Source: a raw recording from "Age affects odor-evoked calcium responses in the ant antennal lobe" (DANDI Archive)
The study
The authors image odour-evoked calcium in the antennal lobe of living clonal raider ants (Ooceraea biroi) and ask whether odour coding differs between young, nurse-like ants (about two weeks old) and older, forager-like ants (about two months old). Ants received five general odorants, two alarm pheromones or solvent.

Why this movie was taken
It is one of many recordings in that collection, not chosen for what it shows. A 61-day-old worker was given 48% 4-methyl-3-heptanol, an alarm pheromone, triggered from 2.4 to 7.4 s. GCaMP6s reports calcium in Orco-positive olfactory sensory axons in the glomeruli (two-photon, right lobe; up lateral, right anterior). Top: mean of 4 planes 25-70 µm deep; bottom: 85-130 µm. Left: fluorescence, with contrast set separately for each row; right: dF/F against the first 3 volumes (dark grey none, brighter a rise, black a fall). There are 40 volumes, 1.21 s apart, 0 to 47.18 s; pixels 0.385 µm. Only 8 of 33 planes are used, so other glomeruli are missed. Planes were aligned in x and y only: depth shifts can cause flicker or lobe-wide mottling, and bleaching slow dimming.

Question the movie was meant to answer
Does calcium change in this older ant's antennal lobe around the pheromone pulse, and if so where, when and for how long?

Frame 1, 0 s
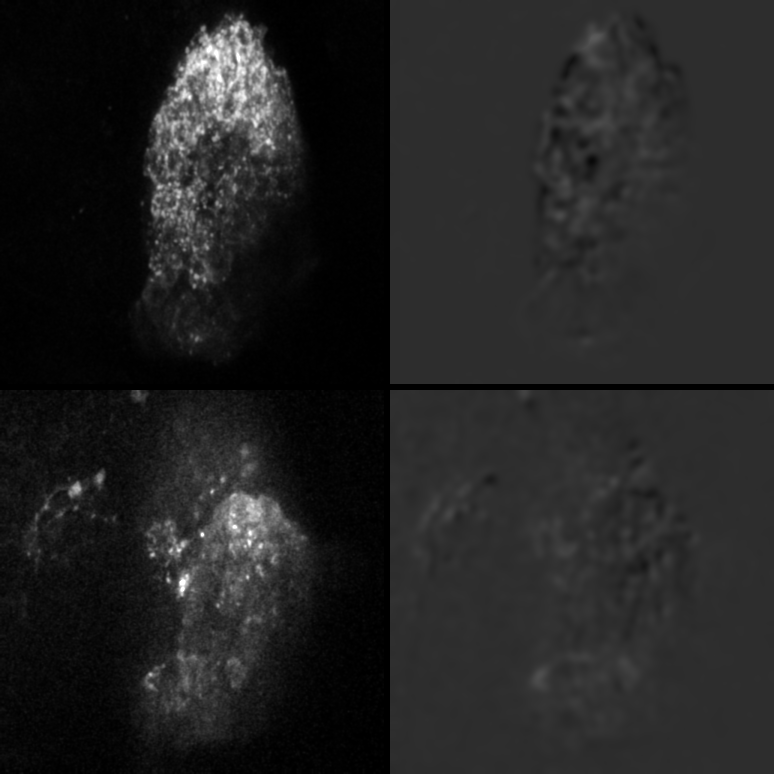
The olfactory sensory axons are at rest here, still 2.4 s before the pheromone is triggered. Each sensory neuron in the antenna generally expresses one odorant receptor with the co-receptor Orco, and in insects neurons sharing a receptor usually converge on the same glomerulus, where they synapse onto projection neurons and local interneurons. Clonal raider ants have roughly 500 glomeruli. When an odorant opens receptor-Orco channels, spikes reach the terminals, calcium enters and GCaMP6s brightens, so the signal reports input to the lobe rather than its output. The pulse tests which terminals a volatile alarm signal recruits in a forager-aged worker; earlier work in this species found that alarm pheromones activate few glomeruli.

In the shallow planes, terminals form a dense, punctate meshwork, brightest laterally; deeper, Orco-positive neuropil is more diffuse, with a bright lateral cap, bright clusters along its posterior edge and a thin, branched process lying farther posterior. These differences reflect reporter level and axon density as well as resting calcium. The dF/F is near zero, with fine light-dark mottling that suggests slight movement. A faint arc in the deep medial lobe is slightly above baseline, perhaps spontaneous activity or a depth shift, but it cannot be an odour response yet.

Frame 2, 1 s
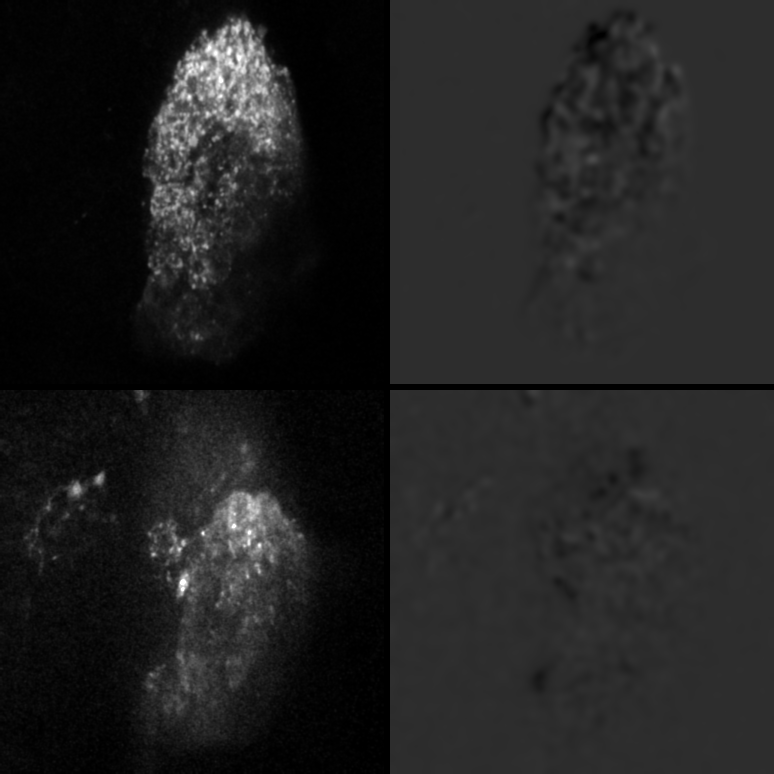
The sensory axons are still at rest, about a second before the pheromone trigger, and no glomerulus shows a sustained calcium rise. The faint arc in the deep medial lobe is gone, and the hook-shaped cluster of terminals at its posterior end has dimmed to slightly below baseline. GCaMP6s usually takes around a second or more to decay, so a brief burst of spontaneous firing could have faded this much. However, the shallow terminals changed at the same time, with the lateral tip going from slightly above to slightly below baseline and the fine mottling rearranging, which fits the tissue moving a little in depth better. The dip need not mean inhibition, because the baseline includes the brighter first volume.

This weakens the case for spontaneous activity in the arc. It also sets the standard for an odour response: a rise filling a glomerulus-sized patch, beginning after the trigger and lasting several volumes.

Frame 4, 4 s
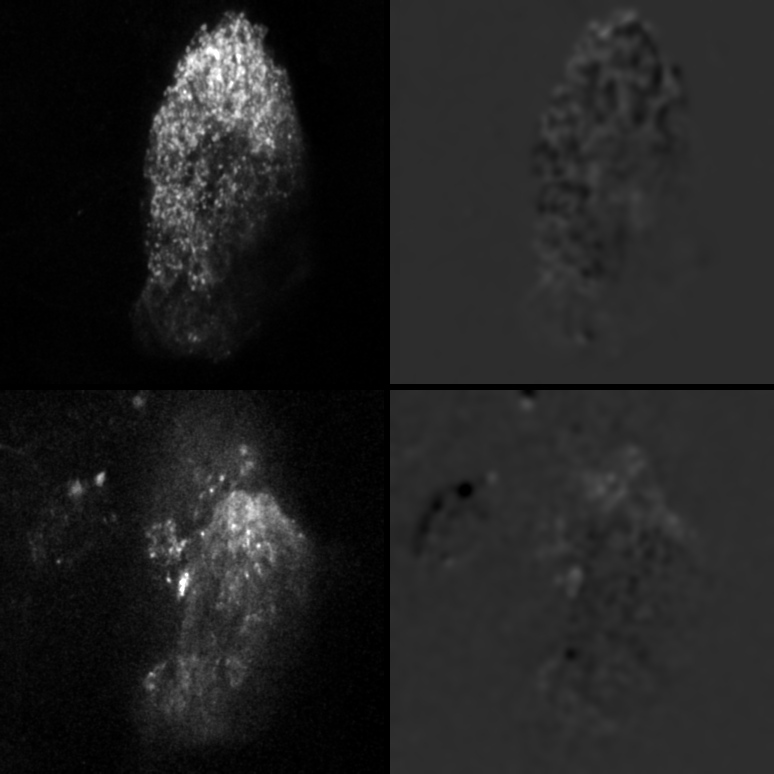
The sensory axons show no clear odour response yet, about 1.2 s after the trigger, though the pheromone may have only just reached the antennae. The strongest change is a loss: the branched process posterior to the lobe has faded below baseline, and most of its fine branches have gone. It was already thinning at 1 and 2 s, before any pheromone was released, so the odour cannot have started this. A small punctum beside it sharpened over the same volumes, so the tissue is probably drifting slowly in depth and carrying the process out of the imaged planes. Inhibition would be a poor explanation for a fibre whose shape disappears.

Faint rises appear just lateral to the deep cap, where small puncta have sharpened, and in the bright cluster on the posterior edge. Early calcium entry into a few terminals could look like this, but the same drift could bring brighter axons into focus. The shallow terminals show only rearranged mottling. Persistence through the pulse would favour a real response.

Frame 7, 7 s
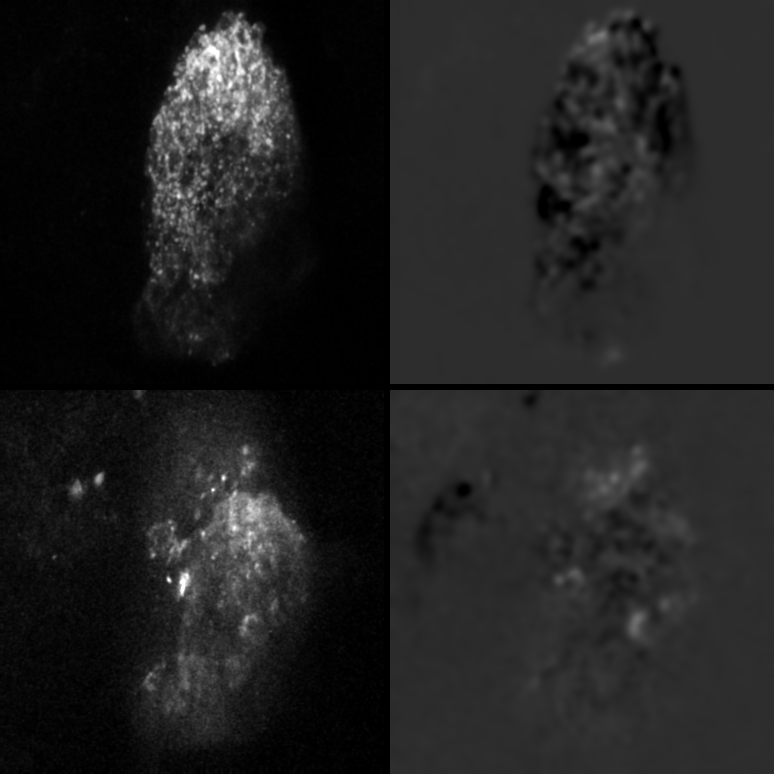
A small group of sensory axons in the deep lobe now gives the first candidate odour response, just before the pulse ends. A curved patch anterior to the midline and toward the medial half is barely above baseline at about 5 s, clear a volume later and strongest now, and its arc of terminals has brightened in the fluorescence. A smaller patch just anterior to it rose from 6 s, in step with the arc. That gradual build-up would fit receptor-driven calcium entry summed by slow GCaMP6s, with terminals perhaps lining the rim of one glomerulus.

Movement remains a rival. Over the same volumes the shallow terminals broke into stronger light and dark patches, with losses along both edges, as expected if bright axon shells slide out of focus. The rise lateral to the deep cap persists but peaked a volume ago and follows shifting puncta, so it is less convincing. The arc climbed straight through that reversal, which is how calcium rather than position should behave. Outlasting the pulse, then decaying smoothly, would favour calcium further.

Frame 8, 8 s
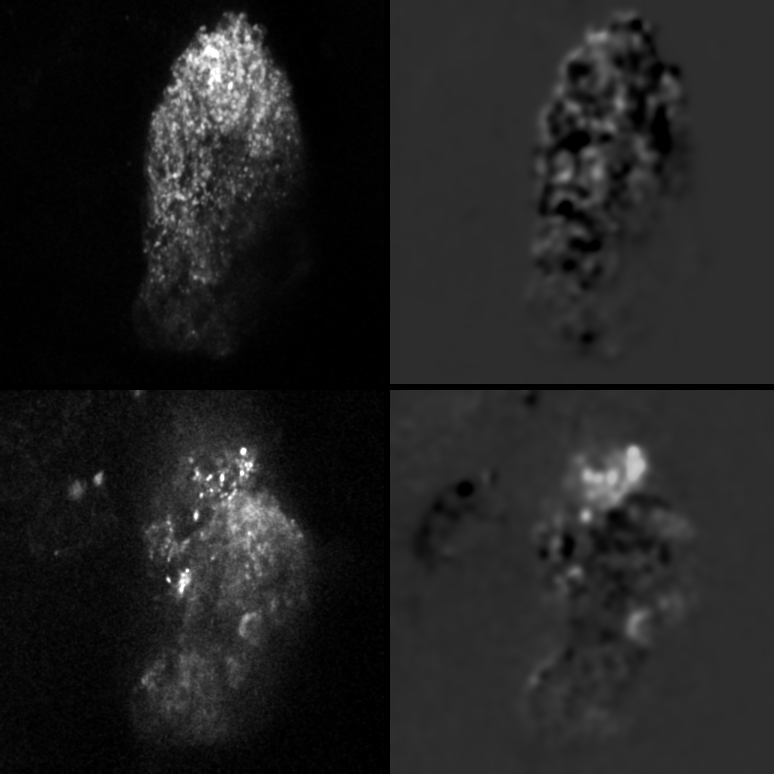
The strongest rise so far is just lateral to the deep cap, where many sharp puncta became bright within one volume, about a second after the pulse ended. A late burst of calcium in sensory terminals could do this, since odorant can linger and GCaMP6s lags spiking, but movement in depth is more likely. Discrete puncta appear where few showed before, looking like the terminals of the shallow meshwork. Meanwhile the bright posterior-edge cluster breaks into separate spots, its neighbours fade, and the shallow terminals blur and rearrange. Axons from another depth have probably slid into these planes, so the size of this rise says little about its cause.

The arc of terminals in the medial half keeps its shape and goes on brightening, by roughly a third in this volume. It has climbed steadily since about 5 s and takes no part in the jump around it, so it remains the better candidate for odour-evoked calcium. One volume beyond the pulse cannot yet separate a lasting response from slow sensor decay or a new resting position.

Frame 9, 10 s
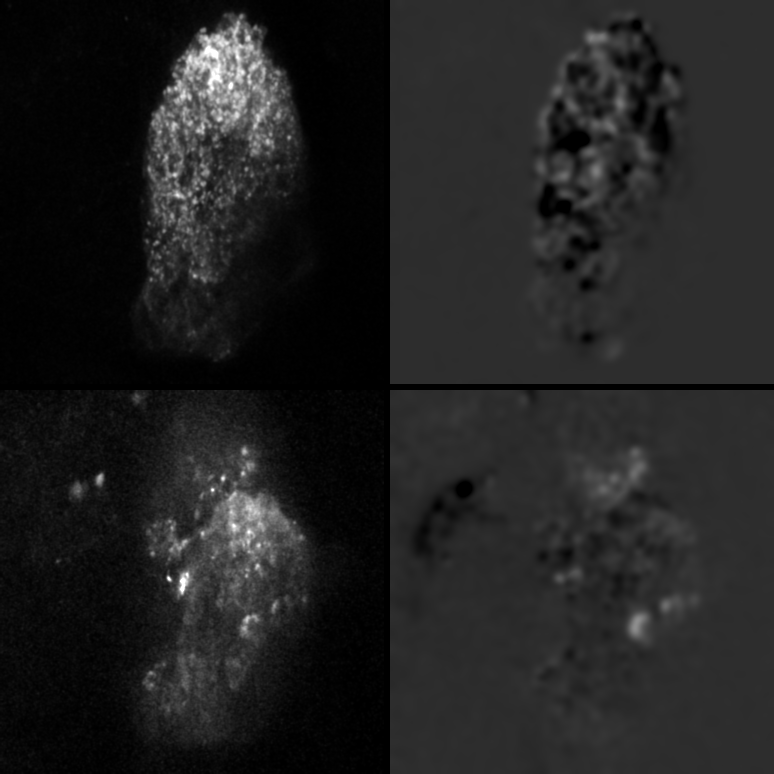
The arc of sensory terminals in the medial half looks more like a real calcium response: it is brighter again, about 2 s after the pulse ended, while the surge elsewhere in the deep lobe collapses. The short row of small patches just anterior to it, rising since about 6 s, is now distinct. The arc and the row have grown together, as terminals recruited by the same odour would while it lingers at the antenna and calcium sums in slow GCaMP6s. A small cluster of terminals at the medial tip of the shallow lobe is also brighter than before the pulse. It was up at 7 s but vanished during the 8 s jump, so its signal depends partly on depth.

The burst lateral to the deep cap has mostly collapsed within one volume. Its puncta thinned out as the cap's outline sharpened and nearby losses eased, which supports a brief depth shift. The return is incomplete: the posterior process is still missing and the shallow mottling persists. A lasting change of position is therefore not excluded for the arc, but the arc kept rising while the surge came and went.

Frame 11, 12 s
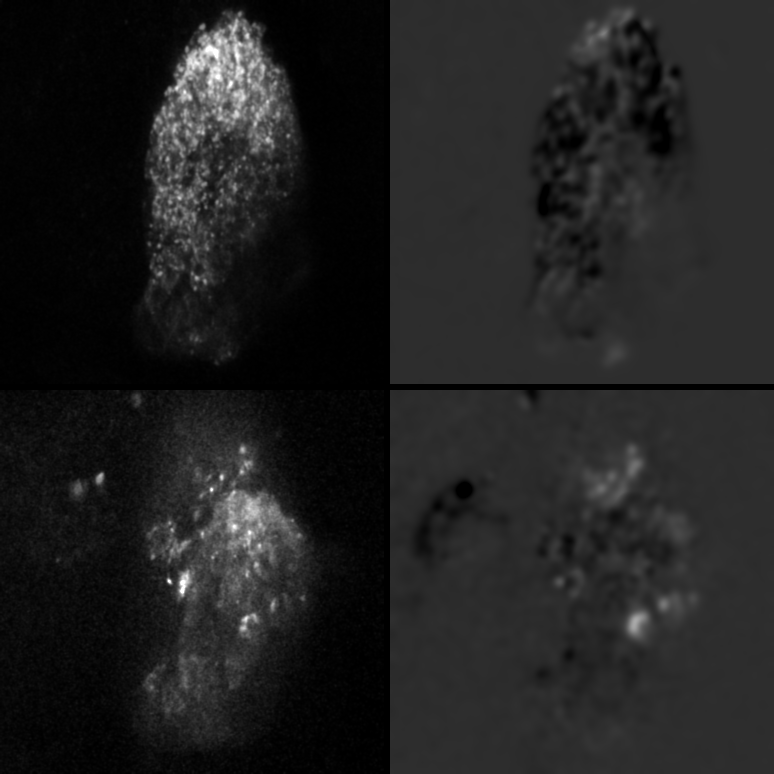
The arc of sensory terminals in the deep medial half is still climbing nearly 5 s after the pulse ended, with the short row of patches just anterior to it. Odour lingering at the antenna could keep these axons firing and their calcium high, with slow GCaMP6s stretching the signal further. In projection neurons of another ant, some glomeruli also peak after the stimulus or stay active beyond it, though over shorter times (PMC2841603). A change in depth alone would be expected to move with its surroundings, yet the rise lateral to the cap has been level since 10 s.

The terminals at the medial tip of the shallow lobe have also gained, a second, weaker candidate. Elsewhere the shallow terminals changed abruptly in the last volume: their coarse patches gave way to finer losses along both edges, while the puncta rearranged. Such widespread re-patterning suggests another movement rather than inhibition. The arc rose through it, which favours local calcium, but the deep neuropil moved little, so the test is weak. The posterior process remains missing, so the tissue has probably not returned to its original position.

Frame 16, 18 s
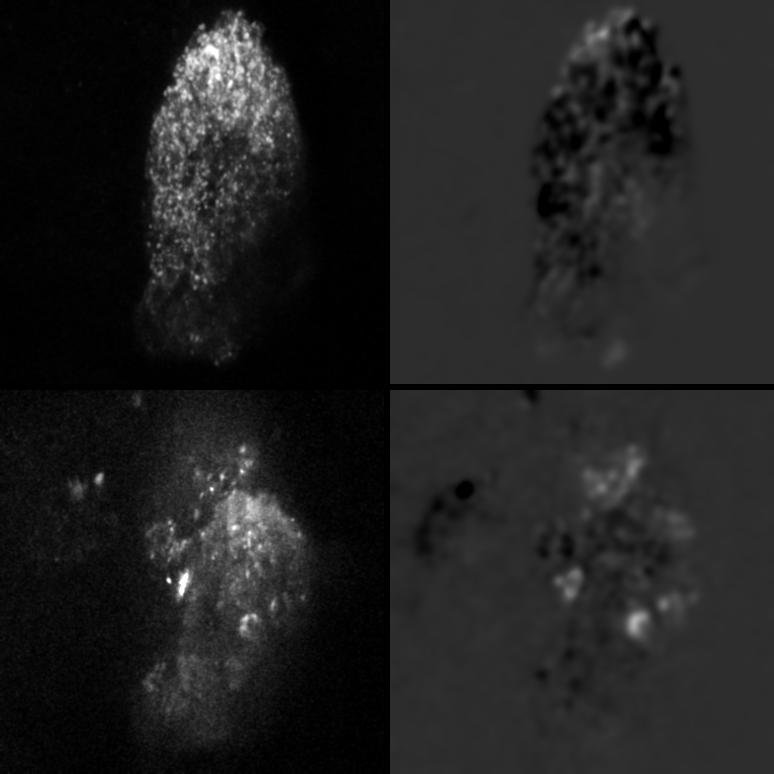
The arc of sensory terminals in the deep medial half and the patches just anterior to it remain near their highest level almost 11 s after the pulse ended. GCaMP6s alone would usually fade well within that time, so the axons are probably still firing to lingering odour. The deep lobe has just tested the alternative: at about 16-17 s the rise lateral to the cap fell to its pre-pulse level and the surrounding terminals came closer to their starting pattern than at any time since 5 s, yet the arc kept about three quarters of its rise. A depth offset alone should have taken the arc away too. The shift reversed by 18 s.

The bright posterior-edge cluster has filled in from a broken ring of spots to a more compact patch. Delayed calcium entry is conceivable there, but the late start and adjacent losses suggest bright axons moving into focus. The small cluster at the medial tip of the shallow lobe is still raised after peaking near 16 s, while the rest of the shallow terminals show only mottling. The posterior process remains missing.

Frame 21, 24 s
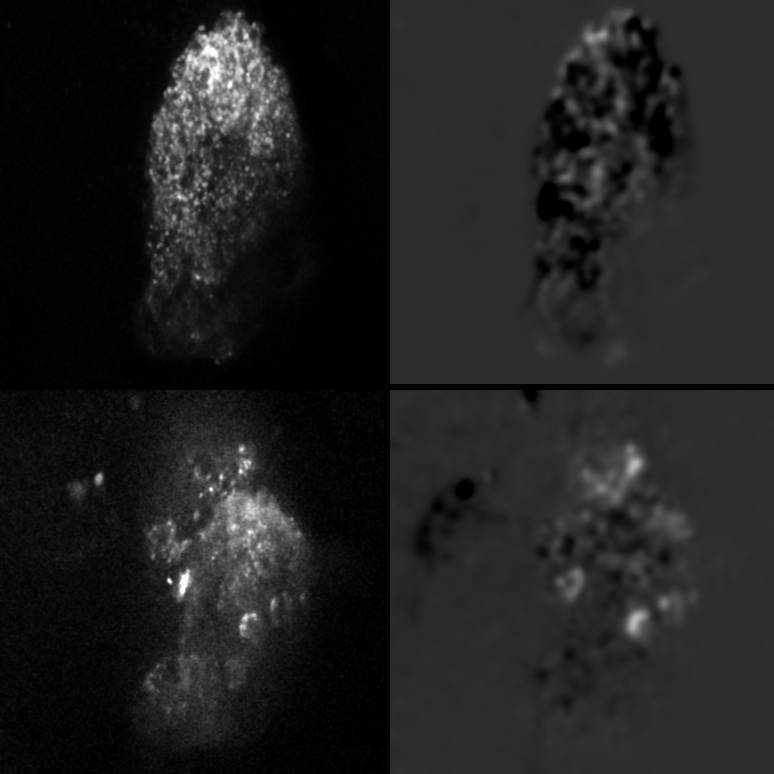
The arc of sensory terminals in the deep medial half is at its highest about now, nearly 17 s after the pulse ended. Since about 13 s it has sat on a broad plateau, broken only by small dips, and the patches just anterior to it have held with it. Calcium could stay this high if odour lingers and keeps the axons firing. The posterior process is still missing, so the lobe has not returned to its first position, but that process had already faded before the arc became clear and the arc has not followed later shifts. A stable depth offset is therefore the weaker explanation.

The posterior-edge cluster looks more like a ring than at 18 s, though its overall rise has not fallen. A changed slice through the same bright axons would explain a changed outline at constant strength. The rise lateral to the cap was level from 18 to 22 s, then strengthened at its anterior end from about 23 s. The small cluster at the shallow medial tip is weakening, and the other shallow terminals gain interleaved light patches and deeper losses. Such scattered, opposing changes fit small movements better than newly recruited glomeruli.

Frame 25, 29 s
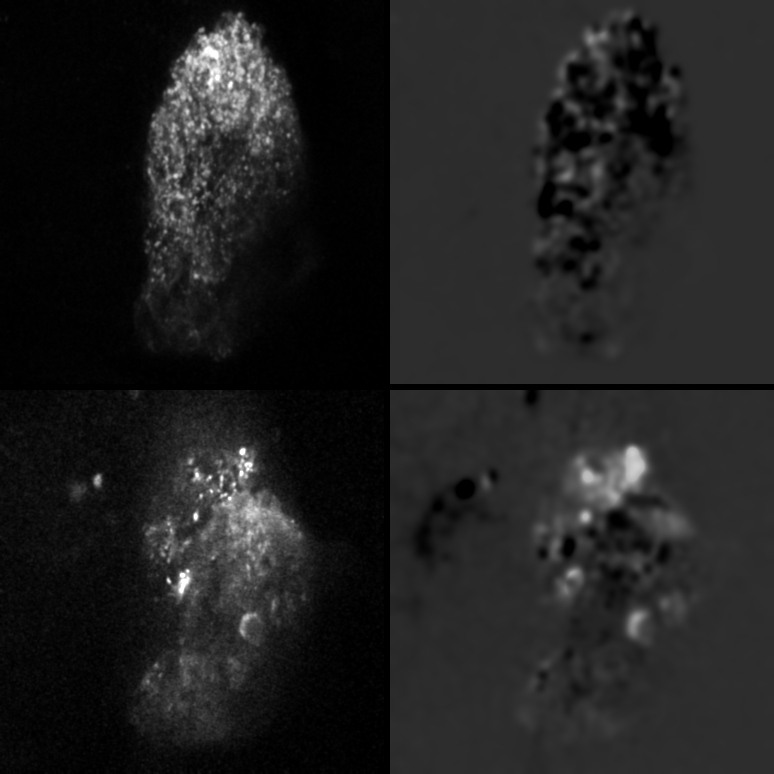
The sensory terminals lateral to the deep cap surge again, starting around 28 s and stronger at 29 s, when many sharp puncta and one compact patch become bright. A late burst of calcium is possible, but the pulse ended about 22 s ago, and the posterior-edge cluster is again breaking into spots, as it did at 8 s. The same pairing without a new odour pulse strengthens the view that both surges came from axons of another depth sliding into these planes.

The arc in the deep medial half is fading at last: it and the patches just anterior to it have weakened gradually since about 24-25 s, before the surge began, and the arc's brightest part has lost about a third of its peak. Calcium leaving the terminals as the odour clears would do this. The arc also has a thinner, rounder rim, probably the axon shell of one glomerulus, so a different slice contributes to its shape during the surge. The small cluster at the shallow medial tip has fallen back to about its starting level. The rest of the shallow terminals still show only mottling.

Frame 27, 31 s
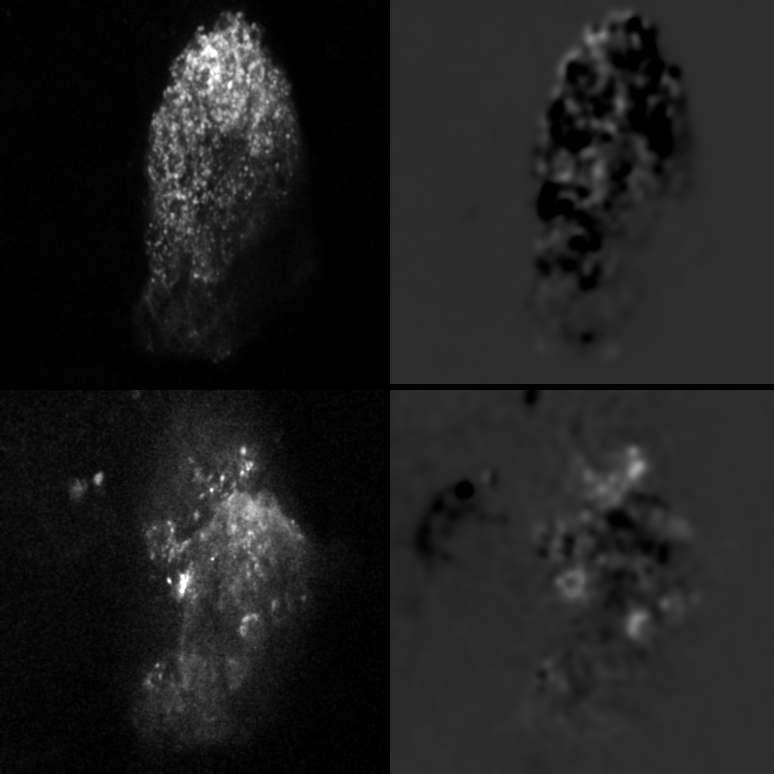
The second surge lateral to the deep cap peaks at about 30 s and ends as the first did: most of its sharp puncta are lost within one volume, and the cap's outline sharpens. GCaMP6s in firing terminals would be expected to dim over several volumes while the terminals kept their positions. Here the puncta disappear as the posterior-edge cluster changes from separate spots to a compact core with a ring of dF/F, so tissue sliding back in depth explains the drop better than falling calcium.

The arc in the deep medial half continues its slower decline and is now at little more than half its peak, about 24 s after the pulse. In this volume it also changes from a thin, round rim to a shorter, broken hook, so its outline depends partly on depth. Its fading does not follow the surge, however: it began earlier and went on through both the rise and the collapse lateral to the cap. That is how calcium clearing from one glomerulus would look beneath a moving lobe. Shallow losses deepen along the posterior edge without any glomerulus-sized rise.

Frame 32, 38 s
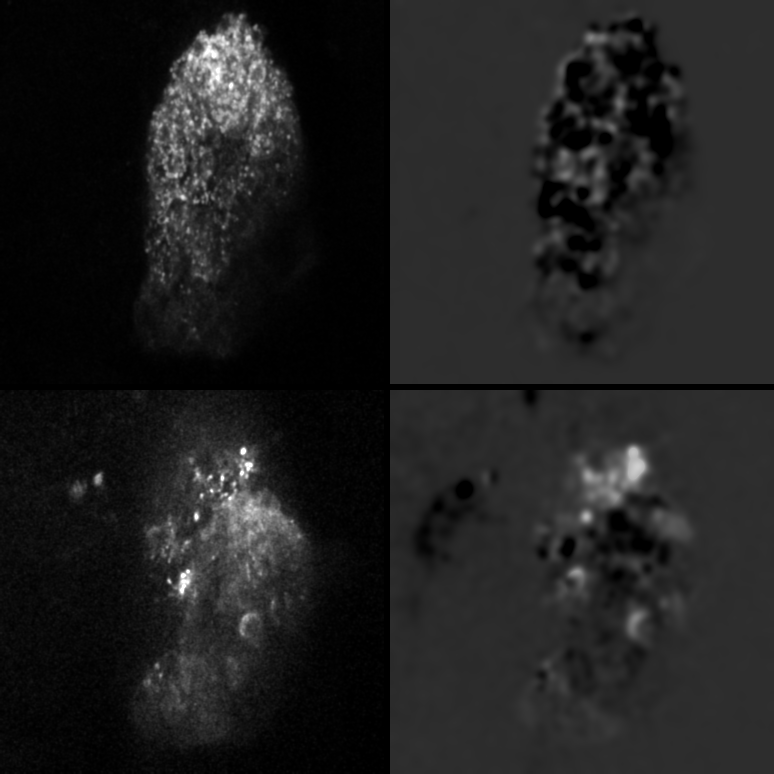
The sensory terminals lateral to the deep cap brighten twice more, briefly at 34 s and more strongly now, with a drop toward 31 s levels in between. Each rise appears within one volume, and each time the posterior-edge cluster splits into spots, losses in the cap deepen and the medial arc changes from a short hook to a thin, rounder rim. The shallow meshwork also softens now, with some terminals outlining small rounded profiles. Separate receptor classes would not be expected to switch together and reverse this way, so the brain is probably moving back and forth in depth, perhaps driven by muscle or haemolymph movements.

The arc stays above baseline about 30 s after the pulse, but at only about half its 24 s peak, and it has fallen little since 31 s. A fast loss followed by a slow tail would fit axons whose drive weakens while some odour remains. The patches just anterior to it have faded further. A lasting depth offset could add to the tail, since the posterior process is still missing, but would not by itself explain a rise and fall.

